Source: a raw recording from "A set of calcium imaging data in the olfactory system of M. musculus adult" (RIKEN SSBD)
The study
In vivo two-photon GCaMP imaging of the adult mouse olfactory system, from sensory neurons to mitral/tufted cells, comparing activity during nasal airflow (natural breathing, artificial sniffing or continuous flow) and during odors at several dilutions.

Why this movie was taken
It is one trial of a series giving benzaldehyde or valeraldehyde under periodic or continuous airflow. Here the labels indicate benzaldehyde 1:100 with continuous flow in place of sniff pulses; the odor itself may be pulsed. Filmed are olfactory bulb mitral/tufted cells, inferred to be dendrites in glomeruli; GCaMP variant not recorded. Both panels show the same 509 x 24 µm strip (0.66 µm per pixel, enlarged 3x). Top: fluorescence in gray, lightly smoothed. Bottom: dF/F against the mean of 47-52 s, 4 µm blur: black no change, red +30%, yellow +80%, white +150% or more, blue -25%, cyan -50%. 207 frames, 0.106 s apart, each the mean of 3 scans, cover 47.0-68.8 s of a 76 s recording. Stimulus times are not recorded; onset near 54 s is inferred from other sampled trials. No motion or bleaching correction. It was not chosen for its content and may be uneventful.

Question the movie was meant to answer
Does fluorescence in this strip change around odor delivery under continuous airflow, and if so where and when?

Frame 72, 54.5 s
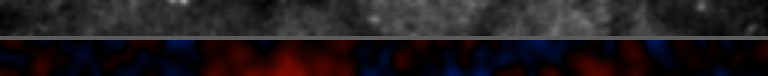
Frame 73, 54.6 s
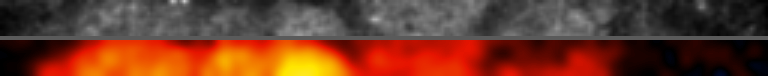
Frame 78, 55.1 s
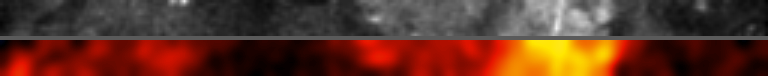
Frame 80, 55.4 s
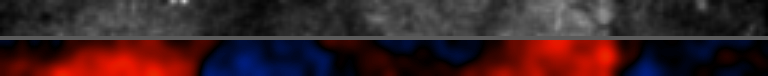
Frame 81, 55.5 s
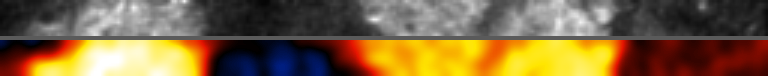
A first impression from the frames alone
The first glomerulus excited by the odor is then suppressed for about 13 s, within the same outline. Seen: this region rises first at 54.5 s and peaks near +80% at 54.6 s. It is below baseline by 55.3-55.4 s, deepens to about -15 to -20%, misses all nine later bursts and stays down about 7-8 s after its neighbours' last burst. The suppressed area has the same two-lobed, domed outline as the initial excitation and stops within a few micrometres of the bursting outer patch, so the same tufts probably fired first and were then suppressed. Inference: because the suppression outlasts the neighbours' firing, ongoing lateral inhibition alone does not explain it. Alternatives are receptor antagonism or block of flow-driven sensory input by benzaldehyde, depolarization block or adaptation of highly sensitive axons, presynaptic inhibition, or long local inhibition. In neighbouring trials cited in the notes, valeraldehyde makes this region burst, so the effect appears to depend on the odor.

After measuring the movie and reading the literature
Benzaldehyde silences one early-firing glomerulus for 13 seconds
In one field of a mouse olfactory bulb, a glomerulus flashed once at benzaldehyde onset and then stayed dark for 13 seconds or more in 3 of 3 trials, missing every later burst of its neighbours; recovery within about a second was seen in 2 of the 3, and valeraldehyde produced no such silence in 2 of 2 trials.

A glomerulus that goes dark while its neighbours fire could be held down by them, or could have lost its own input. The mechanism cannot be tested here: there is no input imaging, dose series or odor-free trial, and all counts come from one glomerulus.

The silence itself is solid. In 3 of 3 benzaldehyde trials the region between the outer patch and the middle glomerulus flashes at odor onset, falls below baseline, and is above baseline at 0 of 27 later bursts. Valeraldehyde gives no such silence in 2 of 2 trials, though it lowers the region mildly. In 96 and 97 neighbours stop at about 60.4-60.6 s, while the region stays flat to about 68 s and nearly recovers within a second. In 98 no recovery is seen by the end. Movement is negligible for this purpose; averaging and blur could not make it.

Trial 98, with sniff pulses, shows that plain airflow normally drives this region strongly. Benzaldehyde leaves 2-5% of that rhythm. However, a neighbour also keeps only 25-27% of its own, so reduced sniff drive is graded and not unique. The similar floor with either airflow, from baselines 2-3 fold apart, looks like complete silence.

Two parts of the first reading need narrowing. First, the shared outline is real (Dice 0.78-0.91), but the suppression matches the region's plain-air response better (r = 0.94), so it marks the glomerulus and does not show that the same tufts fired. Second, 'the first excited by the odor' is only partly benzaldehyde's doing. The region leads by about a frame in 3 of 3 continuous-flow trials, one of them valeraldehyde. The flash is about the size of an air sniff. In 98 it comes about 0.2 s before the next sniff peak is due, so some early excitation is likely.

I favour loss of sensory drive while odor lingers, about 53%, divided between overstimulation and receptor inhibition. Published dual imaging, where dendritic suppression nearly always accompanies reduced glutamate, supports this (PMC8059884). Bulb inhibition is about 37%: glomeruli outside the strip are unseen.

The nearest paper opened, PMC11908152, shows sensitive glomeruli declining at high dose. What may be new is the length of silence to odor and airflow and its abrupt end. Burst-then-silence is known in OMP-lacking cells, but controls keep firing (PMC7198493). The probable source paper could not be read. Axon-terminal calcium across doses would decide.

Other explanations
1. Inhibition within the bulb, pre- or postsynaptic, about 37%. For: A, C and D start firing as B falls; they show an undershoot of 3-5 s themselves; C, D and A also lose sniff amplitude in 98; valeraldehyde excites fewer neighbours. Against: B stays at floor 7-8 s after visible neighbours stop in 96 and 97, while they return to baseline. Unseen glomeruli outside the 24 um strip, or A still firing in 98, could sustain it.

2. Receptor-level inhibition with the flash caused by flow or a valve, 20% (inside the best explanation). For: flash size near that of an air sniff; B leads with both odors. Against: sniff-driven region D shows nothing at B's flash in 100 (-0.02 to +0.05), so a general flow transient is unlikely; a receptor-specific one is possible.

3. Overstimulation of a sensitive receptor, 33% (inside the best explanation). For: early excitation in the same glomerulus followed at once by silence; abrupt exit. Against: no burst is seen on the way out as odor clears; overshoot untestable; no dose series.

4. An external event at 68 s explains the timing of recovery only, about 15%. Sniffs in 98 and 102 go on unchanged to 68.8 s, and no common step is seen in C, D and E.

5. Artefact, about 2%; other 8%.

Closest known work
NEAREST OPENED: PMC11908152: mitral/tufted glomeruli in awake mice, benzaldehyde among the odors; about half show increasing-then-decreasing dose responses, and sensitivity predicts the drop; explained by intra- and inter-glomerular inhibition. Same: sensitive glomeruli lost at high dose. Differs: the decrease is stated not to be rapid adaptation. Left as new, in the passages read: silence of one glomerulus to both odor and airflow for 7-8 s after its neighbours stop, with abrupt recovery.

PMC8059884 (opened): calcium suppression nearly always comes with reduced glutamate; 3.5% biphasic glutamate responses; high dose can turn repeated responses into strongly adapting ones. Supports loss of input. It also allows inter-glomerular inhibition in a small fraction of glomeruli.

PMC7198493 (opened): olfactory neurons lacking OMP are silenced after burst firing by sustained depolarization, also with mechanical stimulation. Same sequence; differs: knockout sensory cells, while controls with OMP keep firing, which counts against the block reading in a normal mouse.

PMC7335155 (opened): widespread antagonism in sensory neurons; mixtures.

PMC5890244 (opened): sister M72 cells give diverse excitation and inhibition; benzaldehyde is an M72 ligand. Here the glomerulus behaves as one.

PMC13116878 (opened): airflow contributes to basal glomerular activity.

PMC9352350 (opened): sensitive benzaldehyde-diagnostic glomerulus in input maps.

PMC6367436, PMC4585128 (not opened; abstracts): strong lateral inhibition is scarce; habituation after 30 s odor reflects reduced peripheral input.

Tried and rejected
Motion, focus, bleaching and clipping as the cause: rejected, with slight vertical motion at one edge spot noted. The shared outline as evidence that the same tufts fired first: rejected, since the suppression matches the air-sniff map better (r = 0.94). 'No extra excitation in 98': withdrawn after the sniff-timing test. A general airflow transient as cause of the flash: unlikely (region D in 100). Intrinsic rhythm of the bursts: not needed, since 1.66 Hz under continuous flow matches the 1.67 Hz sniff, so odor was probably pulsed. A recovery wave across B: no consistent direction. Automatic onset times for B in 98 discarded because they caught ordinary sniffs. Absolute levels not compared between odors, as valeraldehyde movies appear brighter.

PROCESSING: averaging of 3 scans limits the lead to about one frame; 4 um blur and smoothing soften edges and cannot make a 90 um region go dark; the detector offset makes percentages uncertain; the 47-68.8 s excerpt hides any overshoot and the end of suppression in 98. Normalising to baseline cannot cause it, since the gray panel darkens too.

